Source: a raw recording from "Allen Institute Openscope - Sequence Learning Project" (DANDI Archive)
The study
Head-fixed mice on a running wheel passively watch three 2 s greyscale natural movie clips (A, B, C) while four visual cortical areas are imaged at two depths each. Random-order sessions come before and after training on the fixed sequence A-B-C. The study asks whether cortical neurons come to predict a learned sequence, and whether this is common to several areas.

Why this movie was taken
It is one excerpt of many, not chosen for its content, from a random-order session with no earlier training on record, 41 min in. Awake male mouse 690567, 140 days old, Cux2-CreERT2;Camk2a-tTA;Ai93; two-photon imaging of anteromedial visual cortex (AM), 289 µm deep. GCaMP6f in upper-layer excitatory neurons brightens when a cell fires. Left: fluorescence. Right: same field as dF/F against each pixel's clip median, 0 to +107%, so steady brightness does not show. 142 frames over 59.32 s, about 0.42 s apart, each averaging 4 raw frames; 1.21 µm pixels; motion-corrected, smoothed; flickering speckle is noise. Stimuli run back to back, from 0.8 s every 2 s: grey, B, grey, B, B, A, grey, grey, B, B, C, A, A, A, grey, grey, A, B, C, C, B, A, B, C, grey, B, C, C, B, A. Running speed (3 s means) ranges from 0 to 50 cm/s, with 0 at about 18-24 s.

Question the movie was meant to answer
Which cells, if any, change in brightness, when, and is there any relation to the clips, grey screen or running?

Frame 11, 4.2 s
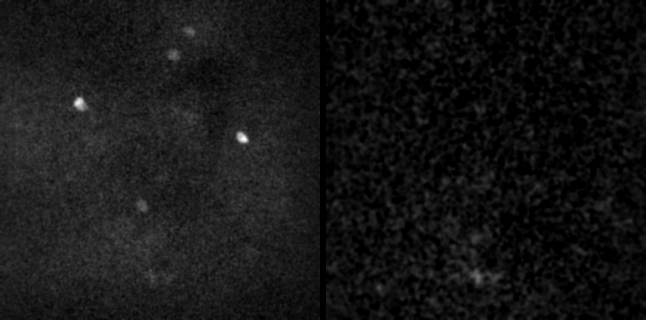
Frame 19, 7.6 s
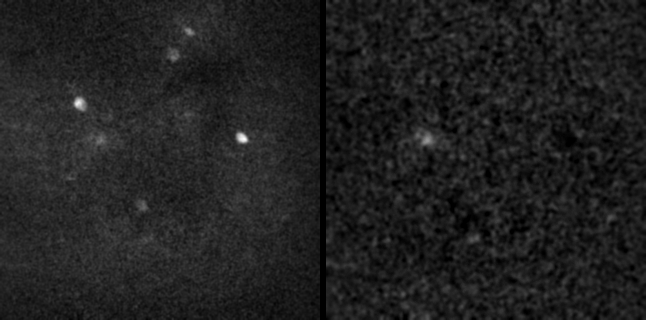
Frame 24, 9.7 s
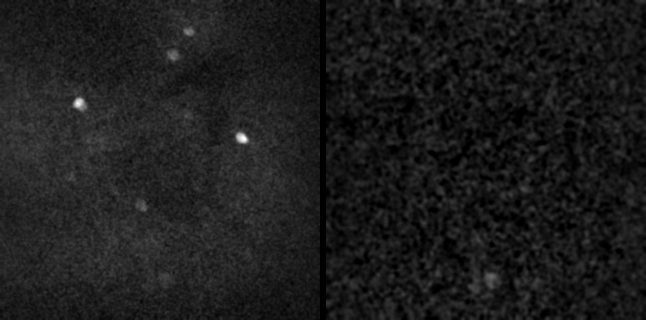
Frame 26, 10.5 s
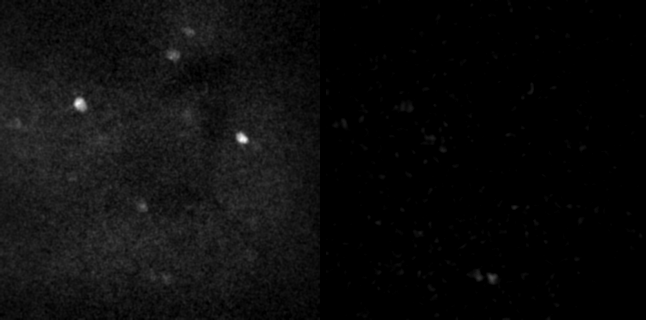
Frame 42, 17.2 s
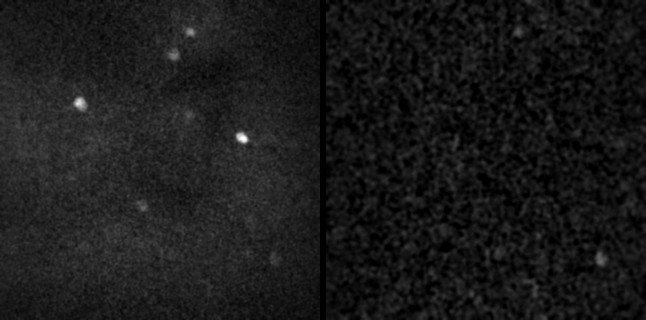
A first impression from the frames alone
A neuron marks a moment 1.3-1.8 s into clip B. The notes record clear rises in six of ten Bs (4.2, 8.4, 10.1, 20.6, 36.2, 46.3 s) and weak ones in three, with none elsewhere. The background is falling at that phase, so the rises oppose the field-wide change. The cell answers with the wheel both turning and still, which argues against locomotion as the cause.

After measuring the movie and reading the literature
One neuron answers late in one film clip
In a mouse watching short film clips in random order, one faint cell in higher visual cortex brightened late in clip B on nine of its ten showings and in none of 19 other showings; the same spot did so weakly on six of ten showings four days later, an ordinary kind of visual response.

What could not be tested comes first. The clip images, eye and pupil records and the full session were not available, so why this cell fires, and whether it does so all session, are open. The day+4 repeat is weak.

What is seen is one faint cell near the bottom of an AM field that brightens late in film clip B: in 9 of 10 Bs and in none of 19 A, C or grey presentations. Six rises are clear and three weak; the B at 50.8 s fails. They peak 1.3-1.8 s after onset, with 0.42 s frames, and begin near 1 s. The first reader's list was right.

Because the cell and the window were picked after looking, I tested for selection. Clip and window chosen on the first 14 presentations predict the other 15 (AUC 0.98, p = 0.0007). Across 123 cell-like spots, all clips and all windows, the family-wise p is 0.0002, and every pixel separating B this well lies on this cell.

Stray screen light raises and lowers the whole field, but equal falls outside B leave the cell flat, and the result holds without background subtraction. Image shifts are tiny and unrelated. Focus cannot be measured directly: one of three steady cells is also brighter late in B, two are not. The neighbour 19 um away favours late B too. Light spread from other cells over that distance is near zero on average and 13% at most; removing more than that costs one or two Bs, leaving 8 of 10. Running is not the cause: a strong response comes at 0 cm/s and the failure at 43 cm/s.

Four days later, during A-B-C training, the registered spot exceeds every A and C value in 6 of 10 Bs (AUC 0.705, p = 0.039). Small changes of centre and disc give p from 0.007 to 0.057. Of its 14 brightest frames, 12 fall in B and two in C, and 5.3% of field pixels reach that AUC. This supports a repeat without proving it. The other four movies cannot test this cell.

The plain reading is visual selectivity for something in B's later part; that content is inferred. Random, untrained order makes a prediction signal unnecessary. Frame averaging blurs the timing but cannot favour one clip; the one-minute excerpt limits how general the claim is.

No source paper was found. The nearest work opened, PMC8397750, reports sparse, well-timed episodes in V1 with stable timing and changing gain; PMC10619982 reports movie selectivity in nearly all visual neurons, AM-PM included, also in still mice. What is left as new is this one cell and its moment.

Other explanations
1. Screen light or background subtraction: about 1%. Field-wide, also falls in A and C with the cell silent; AUC 0.98-1.00 even with no ring.
2. Motion or focus locked to B: about 3%. No lateral shift by phase. Focus cannot be tested directly: of three steady cells one is brighter late in B (AUC 0.83), two are not (0.38, 0.59). A field-wide focus shift would move all three.
3. Running as cause: about 2%. Clip-driven eye movement or pupil change: unmeasured, may contribute.
4. Light from the right-hand neighbour, 16 px (19 um) away: explains at most the 16.8 s B. Four isolated active cells spread on average -5 to +1% of their signal to 16 px, 13% at most in any direction. Removing 10% of the neighbour leaves 9 of 10 Bs above all others; 20-50% leaves 8 of 10. Trial amplitudes correlate 0.19.
5. Prediction or sequence coding: not needed; order was random with no earlier training on record.
6. Generic clip end or luminance fall: rejected; 0 of 12 A and C presentations respond.
7. Chance by selecting a cell and window: family p = 0.0002 over 123 sites.

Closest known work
Nearest: PMC8397750 (passages opened): V1 L2/3 cells answer repeated natural movies in sparse, precisely timed, stochastic episodes with stable timing and changing gain over weeks. Same: timed episode, trial failures, timing kept with lower amplitude on a later day. Differs: V1, 30 s clip, many cells.
PMC10619982 (passages opened): 97% of thalamo-cortical neurons (LGN, V1, AM-PM) have movie selectivity, intact in immobile mice. Same: AM, independent of running. Differs: spikes, a different continuous movie.
PMC8397766 (passages opened): V1 response peaks to a natural movie appear and vanish across sessions. Differs: V1, weeks.
PMC8856714 (passages opened): same mouse line, method and AM, naturalistic movies, decoding far above chance. Differs: population measure.
PMC8285106 (passages opened): GCaMP6f imaging finds higher selectivity than electrophysiology, and fewer responsive cells.
PMC10849505 (not opened; listed): sequence learning in V1.
Left as new: only this one cell, clip and moment; no new principle.

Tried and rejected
Tested and not sufficient: screen light, lateral motion, luminance fall, running, neighbour bleed, selection of window and site. Not testable: focus directly, eye and pupil, clip content, full session. Late-B maps of the other movies show scattered sites; not counted, because many sites were searched with few Bs. The neighbour's registered site shows no B response on day+4. Amplitude decline within the minute is only a trend (p = 0.09).
Processing: averaging 4 raw frames (0.42 s) and smoothing blur onset and peak by about 0.2-0.4 s but cannot create clip selectivity, since all clips were treated alike; the per-clip median affects only the right panel, and my traces use the left. Excerpting is the real limit: 10 Bs out of a session of about an hour, in which selectivity may be less clean.

